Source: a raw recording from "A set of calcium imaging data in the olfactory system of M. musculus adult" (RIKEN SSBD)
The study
In vivo two-photon GCaMP imaging of the adult mouse olfactory system (sensory neurons, their axon terminals in glomeruli, and mitral/tufted cells), comparing activity during nasal airflow and during odors at several dilutions.

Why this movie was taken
It is one trial of a guaiacol/acetophenone series with periodic (artificial sniff) or continuous airflow. It was not chosen for what it shows and may be uneventful. Here: guaiacol 1:1000, continuous airflow (both inferred from file labels; the odor itself may be pulsed), in olfactory bulb mitral/tufted cells, probably dendrites in glomeruli (inferred). GCaMP variant and mouse line are not given. Both panels show the same 509 x 24 µm strip, 0.66 µm per pixel, enlarged 3x. Top: fluorescence in gray. Bottom: dF/F against the mean of 47-52 s, blurred 4 µm; black no change, red +30%, yellow +80%, white +150% or more, blue -25%, cyan -50%. 207 frames, 0.106 s apart, each the mean of 3 scans, cover 47.0-68.8 s of a 76 s recording. Stimulus times are not recorded; odor onset near 54 s is inferred from other trials of the series. There is no breathing trace and no motion or bleaching correction; detector offset is not subtracted.

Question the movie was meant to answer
Does mitral/tufted fluorescence change around odor delivery under continuous airflow, and if so where, when and in which direction?

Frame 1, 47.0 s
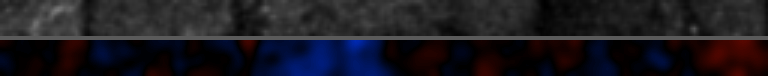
Mitral and tufted cells, the output neurons of the olfactory bulb, are in their pre-odor state here, with calcium fluctuating weakly and unevenly along the strip. Each normally sends one apical dendrite into a single glomerulus, where axons of sensory neurons sharing one odorant receptor release glutamate onto its tuft. Spikes and synaptic depolarization let calcium in, and GCaMP brightens. Periglomerular and short-axon cells, and granule cells deeper down, inhibit these neurons, so an odor can either raise or lower their calcium. Nasal airflow itself can drive sensory neurons mechanically, and continuous flow removes the sniff rhythm that usually paces the bulb. The trial asks what guaiacol adds to that steady drive.

The resting GCaMP signal forms broad, finely mottled domains, probably dendritic neuropil of neighbouring glomeruli, separated by dark gaps that could be vessels or glomerular borders. One domain roughly 80 µm wide, about the size of a glomerulus, sits modestly below its own 47–52 s average, while the tissue at one end of the strip sits slightly above. Because the reference includes the next five seconds, the low domain may simply be less active now than it soon will be. Spontaneous or airflow-driven activity could explain this, as could small tissue movement; odor should not yet be present.

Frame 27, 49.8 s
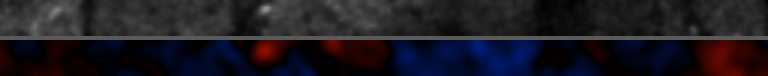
One glomerulus-sized domain fires a train of brief bursts before any odor is expected. The low domain of the first note, closer to 90 µm wide, rises about 7–13% above its average at 47.4, 47.7, 48.1, 48.8 and 49.5 s, as a whole and up to its borders, and mostly sinks below average in between. Such shared, modest swings suggest that the tufts of sister mitral/tufted cells receive common bursts of sensory input or excite one another within the glomerulus. The irregular intervals, about 0.3 to 0.7 s, argue against one strict pacemaker. This supports the earlier idea that the domain was simply between active moments.

Neighbouring domains do not follow: the end domain dips at 47.3 s, peaks near 14% at 49.0 s and is raised again at 49.8 s, while the adjacent one drops at 49.8 s. Landmarks stay in place, which argues against sideways movement, though depth shifts remain possible. A bright spot at the active domain's edge, perhaps a cell body or thick dendrite, follows the same bursts and lingers at 49.8 s, when only parts of the domain are raised. Whether airflow, residual breathing or intrinsic bursting sets the timing is unknown.

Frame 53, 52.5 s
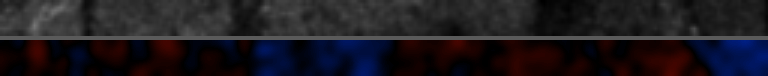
The mitral/tufted network is still in its pre-odor state, with neighbouring domains following separate time courses. The domain at the strip end near the small bright spot, raised at 49.8 s, is back at average within about 0.3 s, dips by 50.5 s, rises briefly to about 4% at 50.8 s, and then stays mostly about 5–8% low from 51.2 to 52.5 s. That course suits brief bursts with quick calcium clearance, followed by a quiet spell. Because the average includes bursts, low need not mean inhibited, though periglomerular or short-axon inhibition is possible.

The bursting domain brightens weakly near 50.6 and 51.2–51.6 s, smaller bursts than before, and is low almost to its borders by 52.5 s, which supports its tufts acting as a unit. The adjacent domain recovers from its drop within about 0.4 s, peaks near 6% at 51.7 s and ends slightly raised. The 51.6 s rise is faint but spans most of the strip except the end domain, so shared airflow drive or a small depth shift could explain it. Nothing here resembles a sustained odor response.

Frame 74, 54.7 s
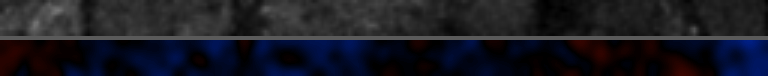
The mitral/tufted network passes the inferred odor onset without a clear odor response; its glomeruli keep cycling through brief, modest bursts. The bursting domain deepens its low phase to about 10% at 52.8 s, climbs back by 53.1 s, peaks about 8% above average at 53.7 s and is low again by 54.0 s, so its tufts still act as a unit. Such a fast fall probably means a short volley of input followed by quick calcium clearance. Its low phases stop near its borders, which argues against tissue movement as the sole cause.

The adjacent domain is only 3–4% raised at 53.2 and 53.6 s, too little to establish common drive. The end domain near the small bright spot bursts on its own schedule, to about 13% at 53.4 s and 10% at 54.2 s, and is low by 54.7 s.

At the opposite end, the domain with bright processes rises by about 6–7% at 54.0 s up to the dark gap, then weakens. An early odor response is possible, but the rise is no larger than bursts elsewhere. The slight lows elsewhere at 54.7 s are likewise too weak to call inhibition.

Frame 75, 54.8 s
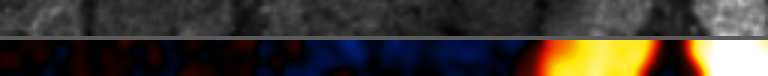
Guaiacol is now probably driving two neighbouring glomeruli: within one frame, about 0.1 s, their mitral/tufted tufts fill with calcium. The end domain jumps from about 7% below average to at least 150% above it. Its neighbour across the dark gap, here called the partner domain, reaches about 90% after staying within about 5% of its average until now. So steep and uniform a rise suggests many sensory axons releasing glutamate together, with sister tufts firing in concert and perhaps exciting one another.

The dark gap between them stays near baseline and the rest of the strip barely changes, including the mid-strip domain that burst before the odor. The response is therefore confined to glomerular units, and a depth shift of the whole tissue is unlikely. The two probably receive different receptor types that both bind guaiacol, although they rise together within this frame's resolution. The weak lows in mid-strip were present before, so they are not evidence of new inhibition. The opposite end stays near average, so its 54.0 s rise was probably not an early odor response.

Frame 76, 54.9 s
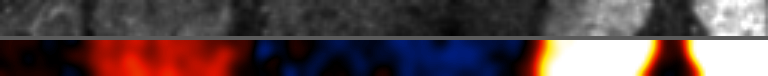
Guaiacol now probably recruits a third glomerulus while the first two keep filling with calcium. Near the opposite end, mitral/tufted tufts in a domain roughly 95 µm wide were close to baseline at 54.8 s and are now about 20–25% above it, up to the dark gaps on both sides. The start, about 0.1 s later, and the smaller rise would fit sensory neurons with lower affinity for guaiacol, which take longer to drive their tufts to fire. Slower odor access or a polysynaptic route could also explain the delay.

The partner domain climbs from about 90% to at least 150%. The end domain was already at the map's ceiling, but its raw GCaMP signal roughly doubles its rise, so calcium entry still outpaces clearance in both. Mid-strip tissue between the responders stays slightly low, much as before, so strong neighbouring activity has not yet produced clear lateral inhibition. The outermost domain with bright processes barely changes, so recruitment remains glomerulus-specific.

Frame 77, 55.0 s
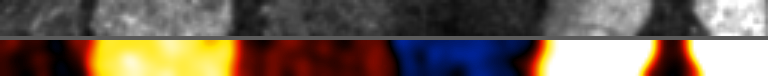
The third glomerulus has now joined the strong response: its mitral/tufted tufts climb from about 20–25% to roughly 100% above average within one frame, and the rise fills the domain up to its borders. It lagged the first two by only about 0.1 s, so its slow start was brief. Sensory input probably crossed the level at which sister cells fire together, with mutual excitation steepening the rise.

Across the dark gap, the nearer half of mid-strip, the same domain that burst before the odor, turns from slightly low to about 10% above average. The farther half instead sinks from about 3% to 8% low over three frames. The sharp divide suggests two glomeruli with different input. The nearer half's rise could be weak recruitment, but it is so far no larger than its earlier bursts, and some light spilling from the bright neighbour is possible. The farther half's dip only reaches the edge of its pre-odor range, so it hints at early inhibition without showing it. In the first two responders the raw signal gains only slightly, so their rise is probably slowing.

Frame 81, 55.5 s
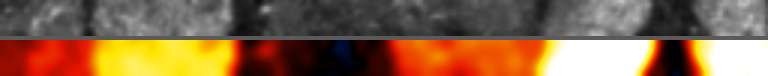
Guaiacol now probably recruits a fourth glomerulus, while the early responders pass their first peak and fall into a trough. The farther half of mid-strip, still slightly low at 55.2 s, rises as a roughly 100 µm wide unit to about 20% above average at 55.3 s and 40–45% by 55.4–55.5 s. Its start, about 0.4 s after the first responders, may reflect weaker sensory input that needs longer to make sister tufts fire. It climbs just as the strong responders fall, so release from brief inhibition could also set the delay.

The nearer half peaks near 28% at 55.3 s, about twice its largest pre-odor burst, and is almost back at baseline by 55.5 s. It is therefore excited too, but input that ended quickly or local inhibition cuts it short, and the separate course supports two glomeruli. The outermost domain climbs more slowly to about 25%.

The third glomerulus peaks near 150% at 55.2 s, drops to about 70% by 55.4 s and begins to rise again. The partner domain falls from about 225% to 140% and recovers in the same frames, whereas the end domain is still falling at 55.5 s, from about 330% to 170%. So large a shared dip suggests that their drive paused briefly.

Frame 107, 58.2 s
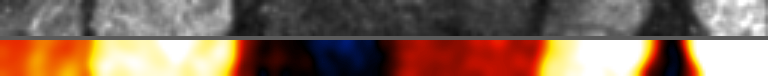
Guaiacol now drives the network in a regular rhythm, one calcium pulse about every 0.6 s. The third glomerulus peaks at 55.7, 56.3, 56.9, 57.5 and 58.1 s, each time near 170–185%, and falls to about 75–85% between peaks. The partner domain swings between about 110–135% and 200–240%, leading slightly, and the end domain between about 180–200% and 325–335%, lagging slightly. So regular and shared a beat, absent before the response, probably means that odor reaches the nose in pulses despite continuous airflow; its interval matches the artificial sniff of the periodic trials. Residual breathing or a network oscillation is possible but less likely.

The farther half of mid-strip and the outermost domain keep the same beat almost in antiphase: the farther half peaks at about 38–47% when the strong glomeruli are lowest and sinks to 14–24% at their peaks. The outermost domain climbs from about 26% to 50% with smaller swings. The nearer half spikes to about 22–24% at 55.9 and 57.7 s but otherwise stays near or below average. This opposition fits lateral inhibition through periglomerular, short-axon or granule cells. Delayed sensory input fits as well: in other mouse work, suppressed mitral/tufted calcium nearly always came with suppressed glutamate input [PMC8059884].

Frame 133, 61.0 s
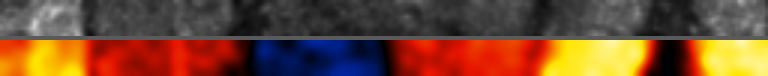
The 0.6 s rhythm runs on and then breaks off, so the odor pulses have probably just ended. Until 60.4 s the third glomerulus keeps pulsing, with peaks easing from about 170% to 157% and troughs near 70–80%; the partner and end domains pulse with it, the partner's peaks shrinking from about 190% to 180%. The slow loss suggests mild adaptation of sensory axons or growing inhibition. After its peak near 60.4 s, the tenth since the response began, the third glomerulus does not rise again: it drops to about 23% by 61.0 s, when the next pulse was due. Calcium entry into its tufts must have nearly stopped. The end domain falls to about 105%, while the partner dips to about 65% and is already back near 95%.

The farther half of mid-strip stays almost in antiphase, its peaks falling from about 37% to 30% and its troughs to about 10%; after 60.6 s it rises to about 29% as the strong glomeruli fall. The outermost domain beats the same way while climbing to about 65%. Such opposition argues against whole-tissue depth shifts and fits release from lateral inhibition, though phase-shifted input remains possible. The nearer half swings weakly between average and about 12% low and is about 9% low at 61.0 s even with its neighbour quiet, so inhibition from that glomerulus alone cannot easily explain its low.

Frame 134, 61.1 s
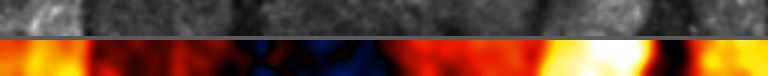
The strong glomeruli are now uncoupling instead of pulsing together. The third glomerulus's mitral/tufted tufts sink further, from about 23% to 12% above average, up to their borders, which suggests residual calcium is being cleared with little new entry. Meanwhile the partner domain gains drive, rising from about 95–100% to 135%, most in its part nearest the dark gap, while the end domain slips from about 105% to 75%. Renewed calcium entry into the partner means it is still being driven: a last, weaker odor pulse, a rebound burst or self-sustained firing among sister tufts could do this, and the movie cannot separate them.

The nearer half of mid-strip moves from about 9% low to almost baseline. A one-frame change of that size is no larger than its ordinary flicker, so it says little about release from inhibition. The farther half stays near 30%, and the outermost domain holds most of its rise, so loss of drive remains glomerulus-specific.

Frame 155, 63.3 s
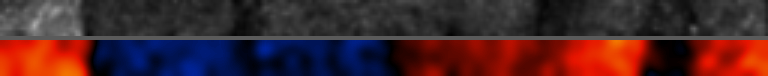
Guaiacol's drive has probably ended, and the strongest glomeruli wind down separately. The end domain's mitral/tufted tufts fall to about 57% at 61.2 s, fire one more burst to about 190% at 61.5 s and a smaller one to about 84% at 62.5 s, then settle near 30% by 63.0–63.3 s. These bursts come about a second apart, off the earlier 0.6 s beat, so rebound or sister-cell firing within the glomerulus is a likely cause. The partner domain peaks at about 145% at 61.2 s and then declines steadily to about 32%. That two-second decline is far slower than the third glomerulus's collapse, so weakening input or lingering firing probably accompanies calcium clearance. The farther half of mid-strip sinks from about 29% to 13%, while the outermost domain declines more gently, from about 60% to 37–47%.

The third glomerulus drops below average by 61.6 s and stays about 9% low up to its borders. Too abrupt for bleaching alone, this fits inhibition, after-hyperpolarization or loss of ongoing activity. The nearer half falls about 15% low at 61.8 s, touches average at 62.0 s, then sinks to about 14% low at 63.0 s while the third is quiet. Inhibition from other glomeruli or shared loss of input could contribute.

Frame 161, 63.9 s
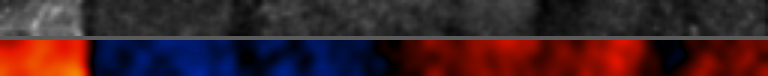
The end glomerulus now loses most of its remaining drive. Its mitral/tufted tufts hold about 25–33% above average until 63.7 s, then fall to roughly 12% by 63.9 s. A plateau followed by a quicker drop suggests that residual input or sister-cell firing was still replacing calcium and then stopped or was inhibited, leaving clearance to dominate. The partner domain weakens over the same time, from about 30% to 18%, keeping slightly more in its part nearest the dark gap. Shared input may therefore be fading, with local firing outlasting it unequally.

The farther half of mid-strip stays level at about 12–16%, so its weak residual drive or slow clearance neither grows nor ends here. The outermost domain fluctuates between about 37% and 47% without a clear trend; slow clearance or continuing weak drive could sustain it. The third glomerulus stays about 8–9% low and the nearer half about 5–9% low, without rebound.

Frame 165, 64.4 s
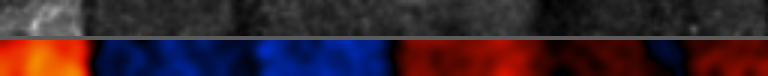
The partner glomerulus now loses nearly all of its remaining guaiacol-evoked activity. Its mitral/tufted tufts fall steadily from about 18% to 6% above average within half a second, including the part nearest the dark gap that had outlasted the rest. The end domain, which dropped first, only holds near 10–13%. The two strongest responders thus shut down a few tenths of a second apart, which would fit local sister-cell firing briefly outlasting fading shared input. The steady slope suggests calcium clearance with little new entry.

The nearer half of mid-strip sinks as a unit from about 6% to 12–14% low, while the third glomerulus across the gap stays about 7–8% low. With every strong responder now weak, inhibition driven by their current firing explains this poorly; lingering inhibition, lost airflow drive or an ordinary gap between bursts fits better. The adjoining farther half stays near 10–15% and the outermost domain near 40–47%, so their weak drive or slow clearance continues, and bleaching or a whole-tissue depth shift alone is unlikely.

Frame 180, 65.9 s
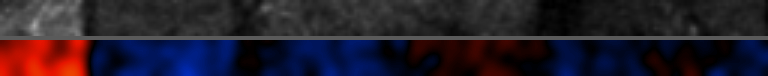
The guaiacol response is now nearly over in most of these glomeruli, whose mitral/tufted tufts pass back through their pre-odor calcium level. The end domain loses its last 12% by about 65 s, and it and the partner domain are about 4–5% low by 65.9 s. That small undershoot could reflect after-hyperpolarization, lingering inhibition or fewer spontaneous bursts, although bleaching and a reference that includes bursts could also produce it. The farther half of mid-strip fades unevenly from about 15% to 3%, consistent with its weak drive ending.

The nearer half recovers from about 12% low to almost average at 64.8 s, falls to 12% low again at 65.1 s, and is back near average by 65.3–65.6 s before slipping; these short swings resemble its pre-odor alternation. The third glomerulus instead stays steadily low, near 8–9%. Their separate courses argue against one suppression shared by both, and against bleaching as the only cause. The outermost domain declines only to about 35% before a sudden small dip at the end. So long a tail probably needs some continuing calcium entry, since most neighbours have already cleared theirs.

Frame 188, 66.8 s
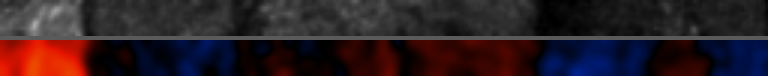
Mid-strip's weakly driven glomeruli now fluctuate slightly upward, while the strongest guaiacol responders stay quiet. The mitral/tufted tufts of the farther half rise from about 3% to 10% above average by 66.4–66.5 s, then ease slightly. Those of the nearer half first dip to about 14% low at 66.2 s, climb back, and are about 3% above average by 66.8 s. Both changes are the size of pre-odor fluctuations, so returning spontaneous or airflow-driven input is probable; waning inhibition could also help. Their staggered timing again supports two separate units.

The third glomerulus recovers only partly, from about 9% to 3% low. The partner and end domains stay about 2–7% low without a clear burst, which fits a lingering after-effect of strong firing, although bleaching could contribute. The outermost domain flickers from about 26% back to 36% within 0.3 s and then stays near 32–35%. This only undoes its brief dip, so it is no sign of renewed drive, but the level that remains is still well above the pre-odor state.

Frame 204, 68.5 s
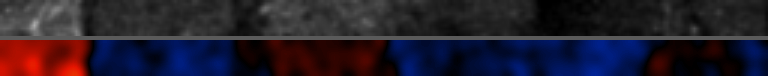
The mitral/tufted network has returned to brief, glomerulus-specific fluctuations, with no renewed guaiacol response. The nearer half of mid-strip drops from about average to 10% low by 67.3 s, rises to about 4% above average at 67.5 s, sinks to 11% low at 67.9 s, then rises as a unit to about 6% above average by 68.5 s. These swings resemble pre-odor bursts, so airflow-driven or intrinsic input probably paces them again. The farther half instead loses its small gain by 67.3 s and is about 6% low at 68.5 s, so its recovery in my last note was only transient. That opposite change across a sharp border argues against a whole-tissue depth shift; lateral inhibition or independent input could produce it.

The third glomerulus touches average at 66.9 s and sinks back to about 7% low. The partner domain, about 8–10% low, and the end domain, mostly 5–9% low, show no clear bursts, so a lasting after-effect or bleaching remains possible. The outermost domain fluctuates but falls from about 32–35% to 21%, suggesting its prolonged drive is waning.

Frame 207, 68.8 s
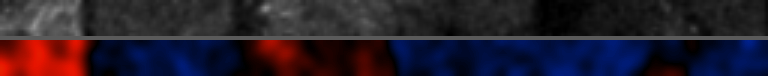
One glomerulus, the nearer half of mid-strip, fires another brief burst while the network otherwise stays in its post-odor state. Its mitral/tufted tufts climb from about 6% to 15% above average by 68.7 s, reaching about 25% in small patches around the bright edge spot, and by 68.8 s half of the rise has faded. The rise stops at its borders, so shared sensory input or sister-cell excitation is probable. The fall within about 0.1 s is as quick as after its pre-odor bursts, which suggests the same kind of short volley, though noise may add to it.

The farther half comes slightly closer to average at 68.6 s, then returns to about 6% low, too little to show a real burst. The third, partner and end glomeruli stay about 2–9% low, and the outermost domain still holds about 21–26%. Fluorescence therefore rose strongly in selected glomeruli from 54.8 s and had largely cleared by about 65 s; the late lows are too weak for this trial alone to separate inhibition from bleaching.

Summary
Mitral and tufted cells receive sensory-axon glutamate in single glomeruli while local interneurons inhibit them, and GCaMP reports the resulting calcium. Between 47 and 54.7 s, glomerulus-sized units showed only brief, irregular bursts of up to about 14%, most often the nearer half of mid-strip. At 54.8 s, probably driven by guaiacol, the end domain and its partner across the dark gap brightened steeply. A third glomerulus followed about 0.1 s later and mid-strip's farther half by about 55.3 s, while the outermost domain built slowly to about 65%.

From then until about 60.5 s the response beat every 0.6 s (about 1.7 Hz). The three strong glomeruli pulsed nearly together, the third between about 75% and 160–185%, and the farther half and outermost domain beat almost in antiphase. The third then collapsed by 61 s. The end domain fired slower bursts at 61.5 and 62.5 s, it and its partner faded by about 65 s, and the outermost domain stayed raised to the end.

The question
Largely yes. Fluorescence rises in selected glomeruli just after the inferred onset: the 54.8 s frame shows two, 54.9–55.0 s a third, and 55.3–55.5 s a weaker fourth. The gap between the first two stays near baseline, and landmarks stay in place, so tissue movement cannot explain it. In four acetophenone trials of the same field the response also starts near 54.7–54.8 s, which points to a timed stimulus.

The 0.6 s beat is absent before and after the response, here and in two continuous-airflow acetophenone trials. In two periodic-airflow trials it is already present before odor, strongest in mid-strip. So steady airflow alone does not impose the beat, and odor arriving in pulses probably does; breathing or a network rhythm is less likely but not excluded without a stimulus or breathing record.

Decreases are small. The nearer half averages about 5% low from about 58.5 s, but was as low at moments before odor. The third, partner and end domains finish about 5–10% low. Bleaching is probably not the main cause, since in the continuous acetophenone trials the partner, which was not excited, ends about 8% above its start. Latency and offset cannot be measured against the stimulus, guaiacol is not proven as the cause without an air-only trial, and uncorrected detector offset makes the percentages approximate.

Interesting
1. Strong and weak responders alternate within each 0.6 s cycle. Lateral inhibition by the strong glomeruli could do this, or sensory input arriving at a different phase; in other mouse work, suppressed mitral/tufted calcium nearly always came with suppressed glutamate input [PMC8059884]. Confidence is high for the rhythm and the opposition, low for the cause. Test by imaging glutamate or sensory terminals together with the tufts, blocking local inhibition, and recording the odor valve.

2. The glomerulus that bursts before odor is excited only briefly, to about 28%, 24% and 22% at 55.3, 55.9 and 57.7 s, then stays mostly low until it bursts again near 68.7 s. In the continuous acetophenone trials it also responds early, to about 95–100%, and fades within a few cycles. Adapting sensory input or growing inhibition could explain this. Confidence is high for the pattern, low for the cause. Test with repeated trials, air-only controls and terminal imaging.

3. Responses end separately: the third glomerulus falls by about 85% in 0.4 s once the beat stops, while the end pair lasts about three to four seconds longer, the end domain with bursts a second apart, and the outermost domain decays over more than eight seconds. Rebound, self-sustained sister-cell firing or lingering odor could contribute. Confidence is high for the different time courses, low for the mechanism. Test with recorded odor timing, terminal imaging and mitral cell recordings.

